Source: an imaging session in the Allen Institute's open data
# Between flashes, a second set of cells in visual cortex signals the picture

When a photograph is flashed again and again before a mouse, most of primary visual cortex pulses with it. The cells that prefer the picture fire, then largely fall quiet until it returns. In this mouse, a band of deeper cells filled the pauses. At 271 µm below the recorded surface, activity late in the blank gap distinguished the pictures nearly as strongly as activity during the flash. Yet the response to the flash was not being held. Largely different cells took over when the picture vanished, and fell back when it returned.

The mouse supplied a second surprise. Judged by its licks it was poor at noticing changes, yet it braked hard for most of those it missed. At such abrupt stops, cortical firing fell by 40–80% for about half a second.

## The circuit and the experiment

Primary visual cortex receives the eye's signals through the thalamus, chiefly in layer 4. Layer 4 drives layers 2 and 3 above it, and layer 5 below sends much of the output. Here 3,401 neurons were followed for 75 minutes in a column 400 µm wide, at eight depths from 38 to 310 µm, about 9.5 times a second. They carried a calcium indicator confined to the cell body and expressed in excitatory and inhibitory neurons alike, so the two classes cannot be told apart. "Fluorescence" below is the calcium signal, which outlasts spikes. "Inferred firing" is an estimate with that slow tail removed.

Layers were not verified. Cell bodies were small from 75 to 231 µm (10–11 µm across) and larger at 310 µm (12.4 µm), and responses came earliest at 156–193 µm. I therefore read 75–116 µm as layers 2/3, the planes around 193 µm as the thalamic input zone, and 271–310 µm as the top of layer 5. Textbook depths would put even the deepest plane above layer 5, so the names are tentative.

The mouse, a six-month-old female on a running disc, was at an early stage of training with natural images. One of eight photographs appeared for 250 ms every 750 ms, with grey in between. After a variable number of repeats the image changed, and a lick within 750 ms earned water. Premature licks postponed the change. The hour held 4,807 flashes and 216 changes. Five minutes of blank screen came before and after, and a 30-second film was shown ten times at the end. The mouse ran for most of the task, averaging 39 cm/s.

## Two groups of deep cells take turns

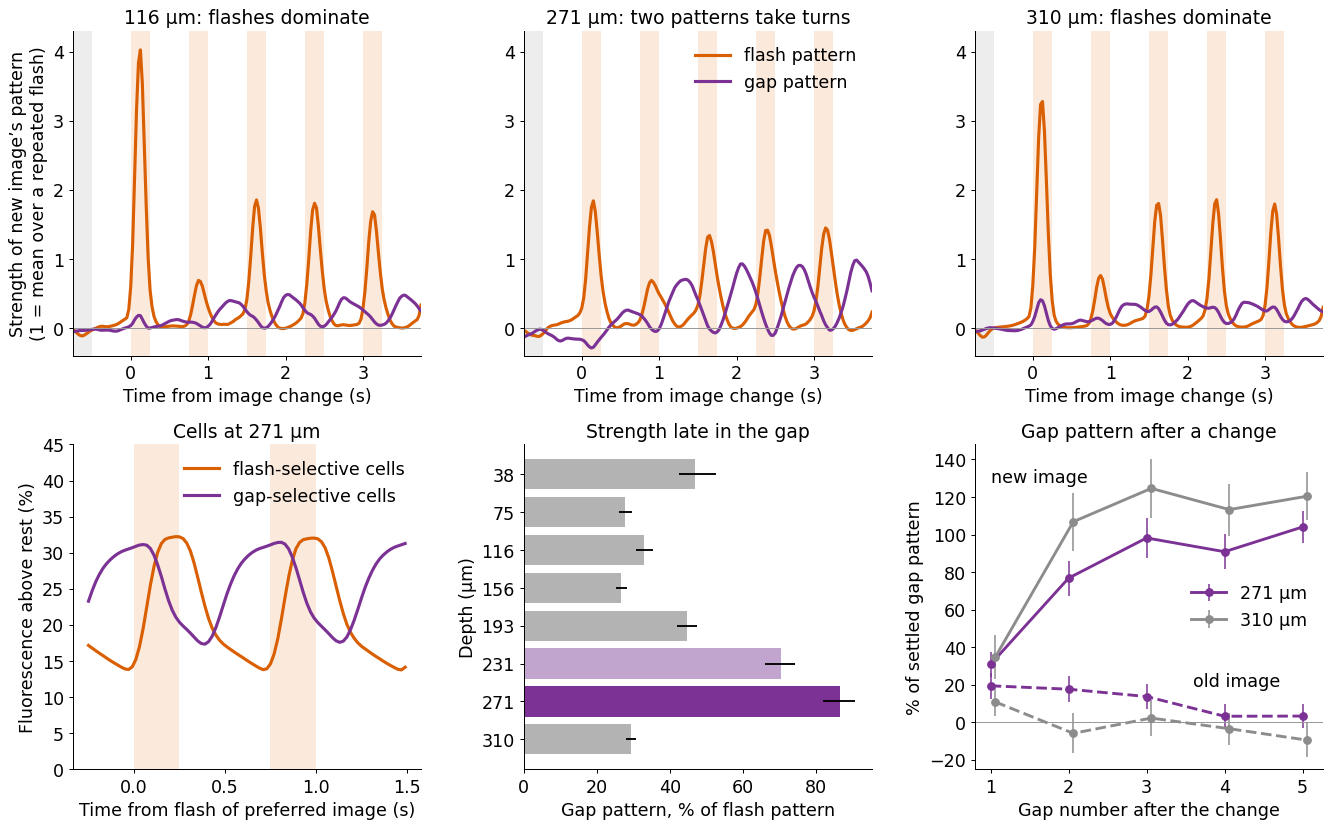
Each image evoked its own pattern of more and less active cells during the flash, and another late in the gap. The upper panels follow both patterns for a new image, with flashes shaded. At every depth, the flash pattern all but vanished between flashes. At 116 and 310 µm only a modest gap pattern replaced it, whereas at 271 µm the two alternated almost as equals.

In inferred firing, the gap pattern had 87% of the strength of the flash pattern at 271 µm (95% interval 82–91%) and 70% at 231 µm. It had 27–45% from 75 to 193 µm, 29% at 310 µm and 47% in the sparse plane at 38 µm. The band at 231–271 µm stood out partly because its flash patterns were weak, but its gap patterns were also twice as strong as those of layers 2/3.

The two patterns at 271 µm were unrelated, with a correlation of 0.05. Image identity explained over 5% of the variation in firing during the flash in 25% of cells, during the gap in 28%, and during both in only 7%. A readout trained on flashes named the image in 90% of other flashes but only 24% of gaps, where chance is 12.5%.

A sluggish indicator cannot explain this. In about nine of ten gap-selective cells, fluorescence climbed while the screen was grey, and in most it fell when the picture returned (lower left). The effect appeared in both halves of the session, held during steady running and survived removal of the background glow around each cell.

Other depths were not empty of information in the gap. A readout trained on the gap firing of 300 cells named the image in 79% of gaps at 271 µm, 75% at 310 µm and 50–60% at 75–193 µm. Gap-selective cells were as common at 310 µm as at 271 µm, but there the flash response overshadowed them.

After a change, the flash pattern at 271 µm appeared at once, while the gap pattern took about two seconds to form (lower right). It reached 31%, 77% and 98% of its settled level in the first three gaps; at 310 µm it was complete by the second. Braking exaggerated the slow start, since the first gap reached 64% when the mouse ran through the change. The old image's gap pattern also lingered at 271 µm, at 18% and 14% in the second and third gaps, when none was detectable at 310 µm.

The gap pattern peaked about 200 ms after the picture ended and had roughly halved by the next flash. It most simply reflects a slow response to the picture's disappearance, or a rebound from image-specific inhibition. Earlier work on this task concluded that the previous image is held in adapted synapses rather than in continued firing (Hu and colleagues, PLoS Computational Biology, 2021). That study recorded layers 2/3, and the deeper cells here did not sustain their flash pattern either. My guess is that they include layer 5a, where local recurrence or a loop through higher-order thalamus could prolong an after-response. In the whisker system, higher-order thalamus targets layers 5a and 1 (Nature Communications, 2020, PMC7335197). Nothing here shows that the mouse uses the signal.

## The middle planes mark both edges of a flash, and the upper planes answer late

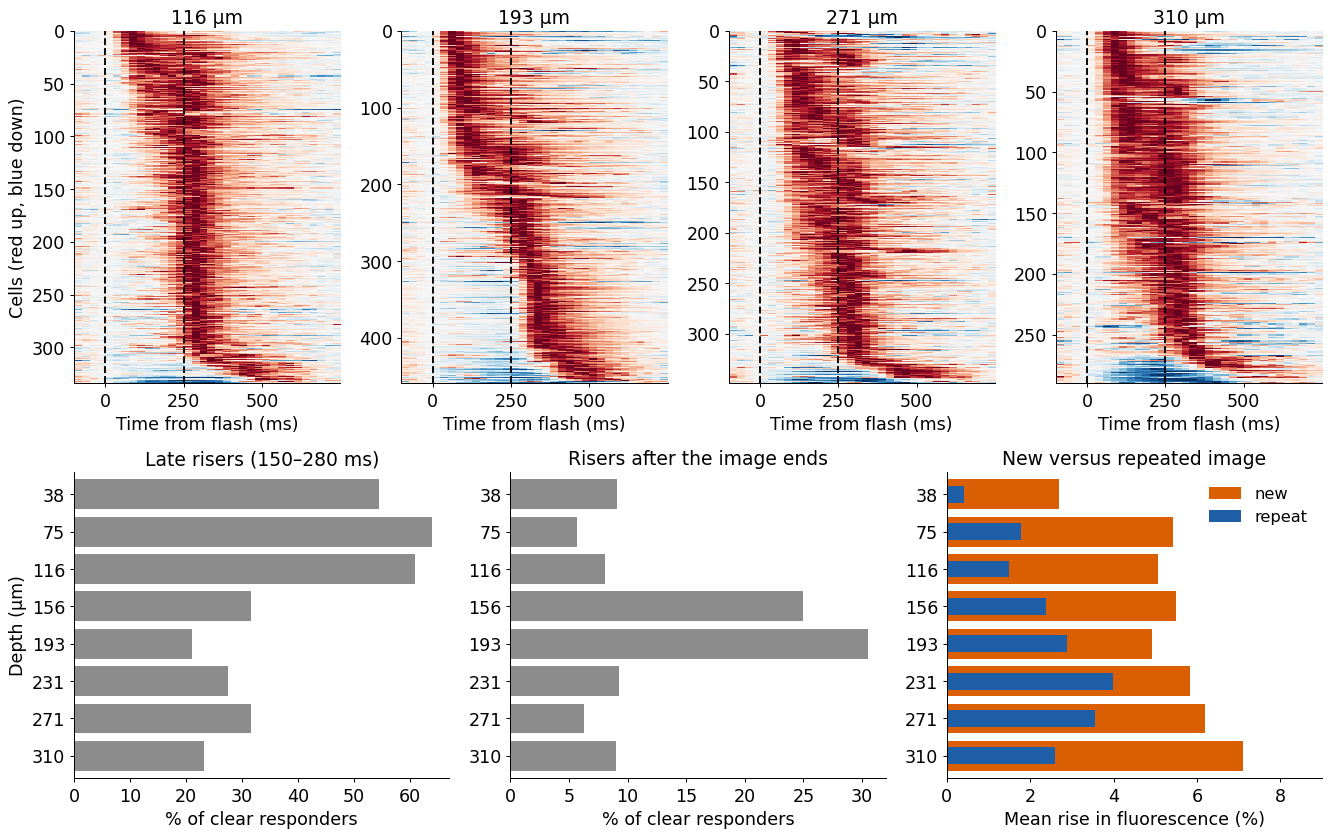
Each row in the upper panels is one cell's response to repeats of its best image, with dashed lines at image onset and offset. The rows were ordered on one half of the trials and drawn from the other. In all, 2,631 cells had a clear, repeatable time course.

Among cells that responded early, those at 156–193 µm reached half their peak in about 60 ms. Early cells at 310 µm took 73 ms, and those at 75–116 and 231–271 µm took 80–85 ms. Absolute times are uncertain by about 20 ms.

The fastest planes also signalled the picture's disappearance. At 193 µm, about 30% of clear responders rose only after the image had ended, as did 25% at 156 µm. At every other depth the share was 6–9%. Thalamic cells respond to both brightening and darkening, and a return to grey reverses the change that the image made at each point. These brisk offset responses probably reflect that input, and might seed the slower gap firing below.

Layers 2/3 were dominated by a different event. There, 61–64% of clear responders reached half their peak between 150 and 280 ms, against 21% at 193 µm. During running, this wave reached half its height at about 230 ms, too early to be a response to the image's end. When the mouse stood still it was a third smaller and came 50 ms later. The late cells were less selective than their early neighbours: image identity explained a median 5% of their flash-to-flash variation, against about 10%. Feedback from higher areas, or the fading of early inhibition, could produce such a wave. Because every flash lasted equally long, a learned expectation of its end is also possible.

## Repetition weakens the upper layers most

A new image raised mean fluorescence by a similar amount, 5–7%, at every depth from 75 to 310 µm (lower right panel above). The depths differed more in their response to repeats. A new image evoked 3.1–3.4 times the rise of a repeated one in layers 2/3, only 1.5–1.7 times at 193–271 µm, and 2.7 times at 310 µm. Inferred firing gave smaller ratios with the same profile, and the profile held when the mouse ran through the change. The late cells of layers 2/3 also started sooner for a new image, rising about 100 ms after its onset.

The middle of the column thus keeps reporting what is on the screen, while the cells above and below emphasise what is new. Sensitivity to change appears to grow within the cortex, plausibly through depression of the synapses that leave the input layer. This task cannot separate such adaptation from a true signal of surprise.

## The cortex registered most changes that the mouse missed

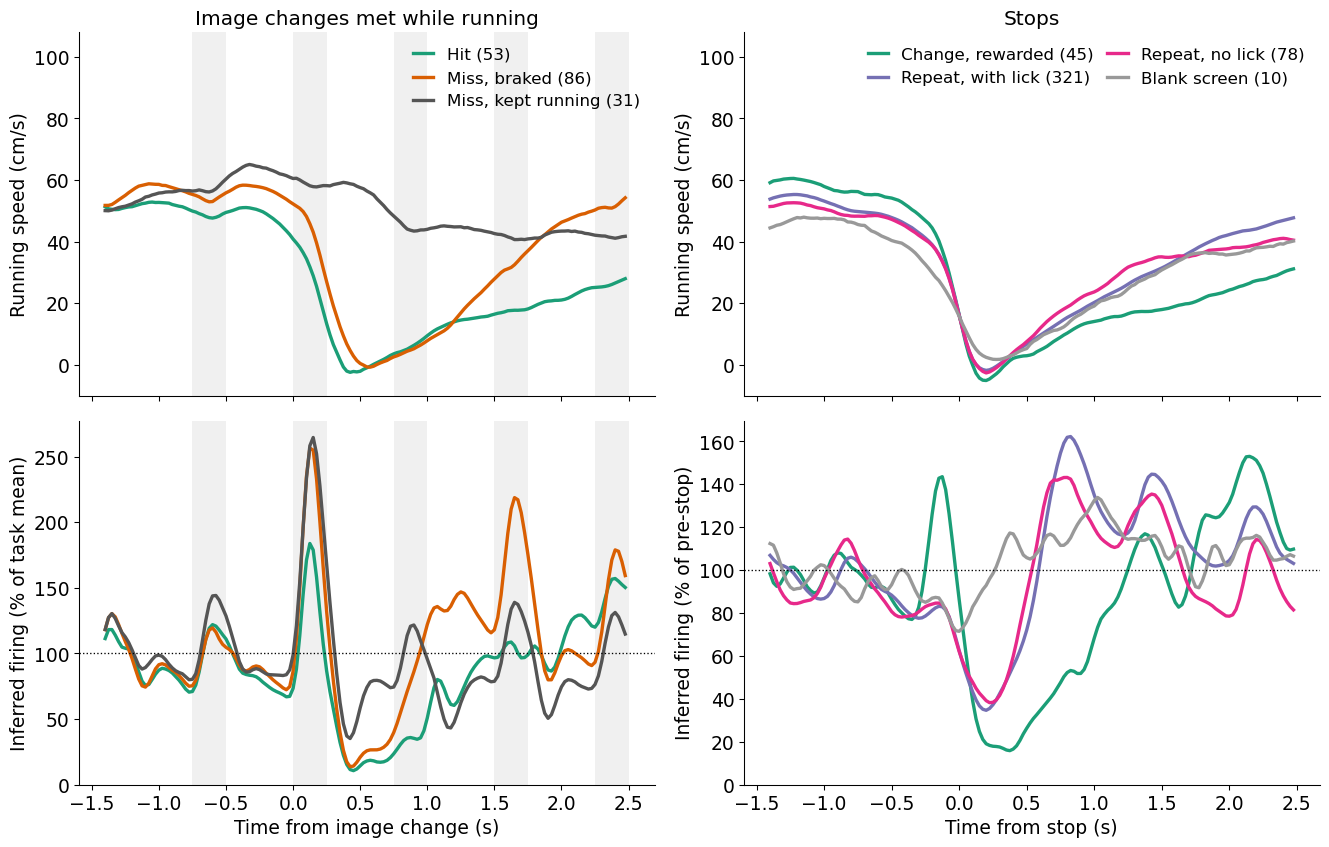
The mouse earned water on only 79 of 209 changes (38%), while licking on 18% of comparable late repeats; seven other changes were rewarded automatically. Its feet did better than its tongue. When running, it at least halved its speed after 82% of changes, against 26% of such repeats. It braked on 86 of the 117 changes that it missed while running, losing half its speed in a median 0.25 seconds. On 34 of those it went on to lick, too late for reward. It met missed changes at a higher speed than hits, 55 against 40 cm/s.

A weak cortical response did not explain these failures. Mean fluorescence rose 6.2% on misses with braking and 5.9% on misses without it. A readout of the population, tested on trials it had not seen, recognised the change on 98% and 97% of these two kinds of miss, and falsely flagged 2% of the preceding repeats. The 13 misses made while slow or still were different, with a rise of about 3% and only eight recognised.

Hits made while running actually drew a smaller response than running misses, 4.0%, and the readout recognised only 81% of them. This is probably an effect of movement. The mouse was often slowing already before a hit, and the difference in fluorescence was no longer reliable once speed before and during the flash was taken into account.

At this stage of learning, then, the main limit on performance seems to lie after primary visual cortex, in turning a detected change into a timely lick. Perception may still have played a part: 22 of the 31 misses without braking were changes to just two of the eight images.

## The column falls briefly quiet at an abrupt stop

The right-hand panels above show what followed a stop. Between 0.1 and 0.5 seconds afterwards, inferred firing fell to about 20% of its earlier level on rewarded changes, and stayed low for a second. Neither change, reward nor licking was required. Firing fell to 48% on 321 stops during repeats with a lick, and to 53% on 78 stops without one. It then rebounded above its earlier level. Stops tended to fall just before the grey gap, when firing is lower anyway, but firing was still only about 60% of that in gaps during steady running.

The fall was uneven. Overall, 58% of cells were reliably suppressed and 18% excited. At 231 µm, 80% were suppressed and 6% excited, whereas at 193 µm the figures were 53% and 28%.

Braking does jolt the brain, but a shift of focus should dim quiet and active cells alike. Instead the most active fifth of cells lost 8% of their raw brightness, and the least active fifth almost none.

Running is known to raise visual responses in mouse cortex, so a stop might simply withdraw that boost. Yet during seven longer pauses, firing was 96% of its level in steady running, although the mouse often touched the spout and was not at rest. Nor was stopping enough by itself. Ten fairly gentle stops in front of a blank screen produced no lasting dip, whereas firing fell to 63% on the gentlest fifth of stops during repeats, and to 41% on the sharpest. The suppression thus seems to need visual drive or engagement in the task. A brief wave of inhibition, or a drop in thalamic drive accompanying the decision to respond, could cause it. So could a blink or eye movement, which could not be checked.

In the first figure, the second flash of a new image draws a weaker response than later flashes. That dip disappeared when the mouse ran through the change, and could easily be mistaken for adaptation.

## Preferences shifted early and then held

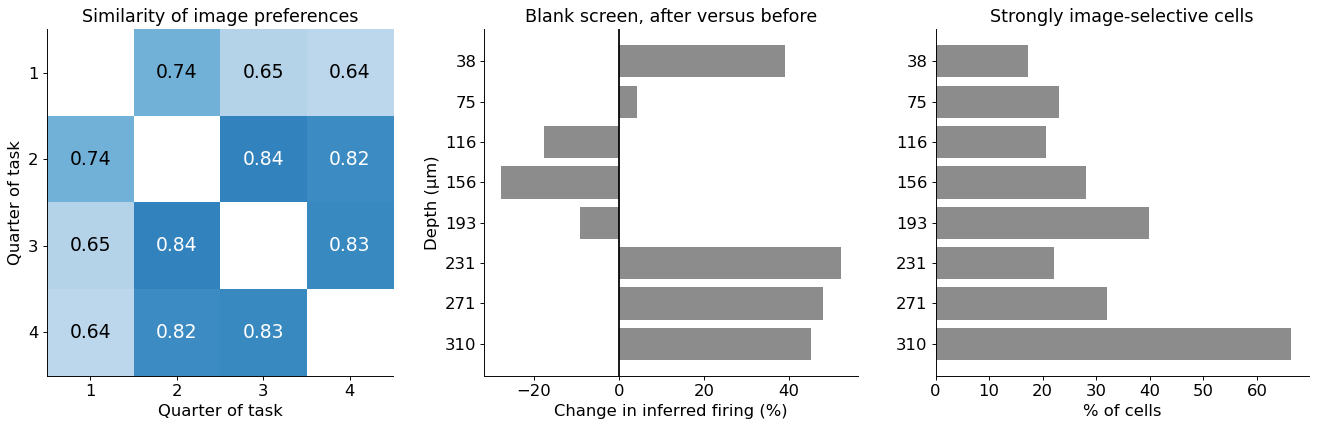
Cells mostly kept their ranking of the eight images. Across all cells with any selectivity, preferences in the two halves of the task had a median correlation of 0.84, against 0.91 for interleaved trials, which sets the ceiling imposed by noise. The favourite image stayed the same in 62% of cells, against a ceiling of 72%. Cells at 310 µm were the steadiest (0.92) and those at 271 µm the least steady (0.78). The most selective third of cells barely changed (0.95, against a ceiling of 0.96).

The drift was concentrated at the start. The last three quarters of the task resembled one another about equally (0.82–0.84), however far apart they were. The first quarter, about 13 minutes, matched them at only 0.64–0.74. The focal plane moved by no more than 1.5 µm over the session, and cells with constant resting brightness drifted as much as the rest.

Activity during the blank screen changed too. At matched running speed, cells at 231–310 µm fired 45–52% more after the task than before it, while cells at 116–193 µm fired 9–28% less. A settling of arousal, pupil size or gaze, or adaptation to an hour of flashes, is a likelier cause than learning. Behavioural state is a recognised contributor to apparent drift (eLife, 2022, PMC9481246).

## Almost no detected cell was indifferent

With hundreds of flashes of each image, 97% of cells distinguished the images better than chance, and 95% followed the film repeatably. Only about ten cells passed no visual test, most of them at 38 µm, near the border of layer 1. They were rarely active, though five changed their signal when the mouse stopped.

Most of this selectivity was weak. Image identity explained more than a tenth of the flash-to-flash variation in fluorescence in only 31% of cells, or 15% for inferred firing. The share for fluorescence was 21–23% in layers 2/3, 40% at 193 µm and 66% at 310 µm (right panel above). The film gave a similar trend, with the median correlation between repeats climbing from 0.04 at the top of the column to 0.43 at the bottom.

Cells that look unresponsive in shorter experiments may thus be weakly tuned rather than blind, perhaps because most share in the column's visual input while few are driven far past threshold. The faintest tuning could also be stray light from neighbours, although it survived removal of the background glow. The count covers only detected cells. Truly silent neurons may have been overlooked, especially at depth, where only the more active ones stand out.

## What one session can say

In this column, cells a few tens of micrometres apart gave different accounts of the same flashes. The middle planes marked when a picture came and went. The upper planes stressed that it was new, the deepest plane named it most reliably, and a band just above named it again, through other cells, after it had gone. That last result rests on two neighbouring planes in one mouse. Withholding occasional flashes, or lengthening the gap, would show whether those cells hold a memory or only echo the last flash.

